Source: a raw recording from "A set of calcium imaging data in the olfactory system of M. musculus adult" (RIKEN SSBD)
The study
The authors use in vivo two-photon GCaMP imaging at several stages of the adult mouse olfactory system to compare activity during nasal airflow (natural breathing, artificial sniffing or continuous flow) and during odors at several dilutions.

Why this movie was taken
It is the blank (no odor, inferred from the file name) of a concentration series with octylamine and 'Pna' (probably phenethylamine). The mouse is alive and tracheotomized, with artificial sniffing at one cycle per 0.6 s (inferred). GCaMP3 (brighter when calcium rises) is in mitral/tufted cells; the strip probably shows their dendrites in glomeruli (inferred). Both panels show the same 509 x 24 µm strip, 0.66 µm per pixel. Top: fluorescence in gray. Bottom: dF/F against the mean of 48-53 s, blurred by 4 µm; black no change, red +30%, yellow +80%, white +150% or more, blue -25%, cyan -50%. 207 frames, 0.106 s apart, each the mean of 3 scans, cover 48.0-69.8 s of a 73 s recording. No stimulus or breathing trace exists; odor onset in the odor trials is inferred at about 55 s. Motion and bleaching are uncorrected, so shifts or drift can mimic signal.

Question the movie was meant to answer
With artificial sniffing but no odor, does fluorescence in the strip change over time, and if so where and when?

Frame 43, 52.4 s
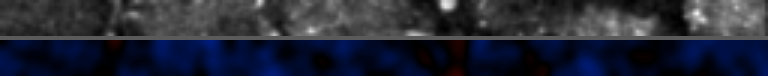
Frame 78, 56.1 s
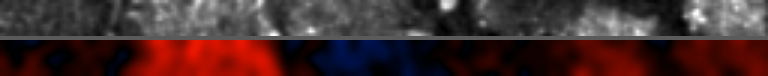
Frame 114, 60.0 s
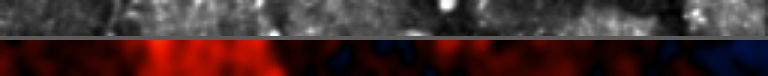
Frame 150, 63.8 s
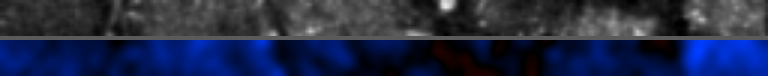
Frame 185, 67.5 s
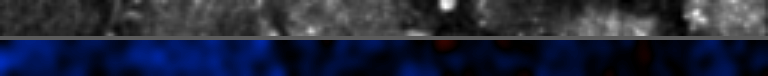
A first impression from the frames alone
One glomerulus gains strong sniff-renewed drive in a no-odor trial. Seen: the domain's GCaMP3 signal jumps within about 0.2 s at 56.1 s, rises again with each sniff as the peaks shrink, and is gone by 62.9 s. Its borders stay put and the adjoining middle tufts do not join. The notes measured a 39% first peak and about 6.3 s duration, close to the odor trials. Established: many receptor neurons respond to pressure as well as odor. Inference: valve switching changed the flow, or solvent or residual odor reached one sensitive glomerulus. If so, subtracting a blank is not subtracting zero, and weak-dilution responses in this domain could be misread as odor coding.

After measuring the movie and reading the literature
A 'no-odor' trial still excites one glomerulus
In the single no-odor trial available, one roughly 90-micrometre patch of the mouse smell centre lit up with eleven sniffs in a row, and the same patch was also active in all three trials of one odor at strengths spanning 27-fold, so this 'blank' may not have been a true zero; why is untested.

What cannot be tested comes first: there is one blank, one mouse, one trial per dilution, and no flow, valve or vapor record. The event is seen; its cause is not.

Seen: in 1 of 1 blank, at 56.06 s, a domain about 90 µm wide leaves its sniff rhythm and peaks within about 0.2 s. Eleven sniff-locked peaks follow, shrinking from 0.77 to 0.28 in top-panel units, and the signal is at baseline by 62.9 s. Every sampled pixel in the domain rises by more than 10%, none in its neighbour. Image shifts are tiny, no frames repeat, and the three row bands agree. Averaging three scans per frame, blurring or excerpting could not create this. The domain is not strictly alone: a bright spot and the right-hand domain rise modestly. The left-hand domain joins the first sniff, but it has similar peaks at other times.

The domain is also raised in 3 of 3 Pna trials, by +0.23, +0.23 and +0.25 across 27-fold dilution, while suppression of domain E weakens from -0.24 to -0.15. It has no comparable peak outside the stimulus window in any of five movies. Against a common stimulus, octylamine 1:100 shows only a brief rise and then suppression.

Cause, inferred: a vapor other than the named odors, from solvent or tubing, is the best single explanation, at about 50%. Two other sniff-modulated domains keep their amplitude and phase, against a large flow change; a change felt by this glomerulus alone remains possible. E is suppressed in 4 of 4 odor trials but not in the blank, against simple carry-over. A mislabelled trial cannot be excluded.

In Pna trials the domain starts low (first peaks 0.13-0.31) and bursts to about 1.0 at 61.5-61.9 s. I had read this as the blank's stimulus being unmasked. Two checks weakened that. The spatial match to the blank (r = 0.87-0.95) falls to 0.44-0.78 without the domain, and to 0.29-0.35 without its left neighbour too, when octylamine offset matches better (0.64). And the burst is essentially one sniff, rising as E recovers, so ordinary rebound fits equally. OFF responses are known in juxtaglomerular neurons (PMC3578271), and glomerular mixture imaging found little suppression (PMC3243692). I put unmasking at 0.18.

What stands is practical: in this mouse and domain, subtracting this blank is not subtracting zero, and the Pna-trial signal should not be read as Pna coding without further controls. Active blanks are a recognised hazard (PMC9352350). The source paper could not be read and may plot this trial. Interleaved valve-omitted, empty-vial and solvent-vial blanks with flow and photoionization recorded would decide the cause; Pna pulses of varied length would test unmasking.

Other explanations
1. Flow or pressure change at valve switching on a mechanosensitive glomerulus, about 20%. For: B is sniff-modulated at baseline, and receptor neurons can be mechanosensitive. Against: C/F amplitude and phase unchanged; possible delay, weak. A flow change felt by B alone is not excluded.
2. Residual octylamine or Pna, about 12%. For: 3 of 3 Pna trials raise B. Against: E is suppressed in 4 of 4 odor trials but +0.07 in the blank; B flat over 27-fold; octylamine suppresses B; the blank is file 1 (order inferred). A receptor saturated by trace Pna is possible.
3. Mislabelled trial or a different odor, about 9%: cannot be excluded from pixels.
4. Spontaneous burst or state change, about 6%: against, 0 B peaks outside the window in 5 movies, but each is only 22 s long.
5. Motion, focus, bleaching or display artefact, under 3%: shifts tiny, all pixels and row bands agree, neighbour C flat.
For the Pna offset burst alone: post-inhibitory rebound or a true OFF response are at least as likely as unmasking. The burst is essentially one sniff (half-fall 61.9-62.4 s) and rises within about 0.4 s of E's half recovery: B/E 61.14/61.57, 61.67/61.57, 61.25/61.25 s.

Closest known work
Nearest opened: PMC3578271 (passages): OFF responses timed to odor offset in juxtaglomerular neurons. Same: increase at odor end. Differs: single cells; no glomerulus that is also active in a blank. Left as new: only the combination, in one mouse, of a blank-active glomerulus that is reduced early in Pna trials and bursts at Pna offset.
PMC12506969 (passages): airflow activates bulb glomeruli; summarises Iwata 2017 (phase unchanged across airflow rates, odors shift phase). Differs: behavioural airflow task, no event confined to one glomerulus in a blank.
PMC9352350 (passages): used blank and solvent controls and washed eductors against adsorption and cross-trial contamination; the hazard is recognised.
PMC3243692 (passages): binary mixtures; 5.7% suppression and no overall suppression of glomeruli answering one component. Counts against masking as a common outcome.
PMC8059884 (passages): diverse glutamate dynamics; lists Balu & Strowbridge 2007 on mitral rebound discharge (reference only).
PMC13116878 (passages): basal glomerular activity depends on airflow, little on ambient odor.
PMC6435593 (abstract only): propylene glycol solvent can be detected by humans.

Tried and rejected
Motion and focus: rejected (flat C and fixed borders; row bands). Duplicates or saturation: none of importance. General flow increase: no amplitude or phase change in C or F. Simple carry-over: disfavoured by absent E suppression. Spatial fingerprint of a shared stimulus: my own claim, withdrawn after removing B and A. A as a partner of B: weakened, A has comparable peaks without the event. Drive outlasting the odor at offset: not supported, because B rises together with E's recovery and its fall may be indicator decay. A 4-SD threshold missed late sniffs; template residual 'last' times are inflated by the post-event dip and not used. A further file was not offered; two last searches refused, so offset unmasking was searched only in checks.
Processing: each frame averages 3 scans (0.106 s), about 5.7 frames per sniff, so sniff peaks are resolved but latencies below about 0.1 s are not. Averaging, blur and the 48-53 s baseline cannot create an abrupt, bounded, eleven-sniff event. The 22 s excerpt and 24 µm strip limit what can be said about spontaneous events and about other parts of the glomerulus.

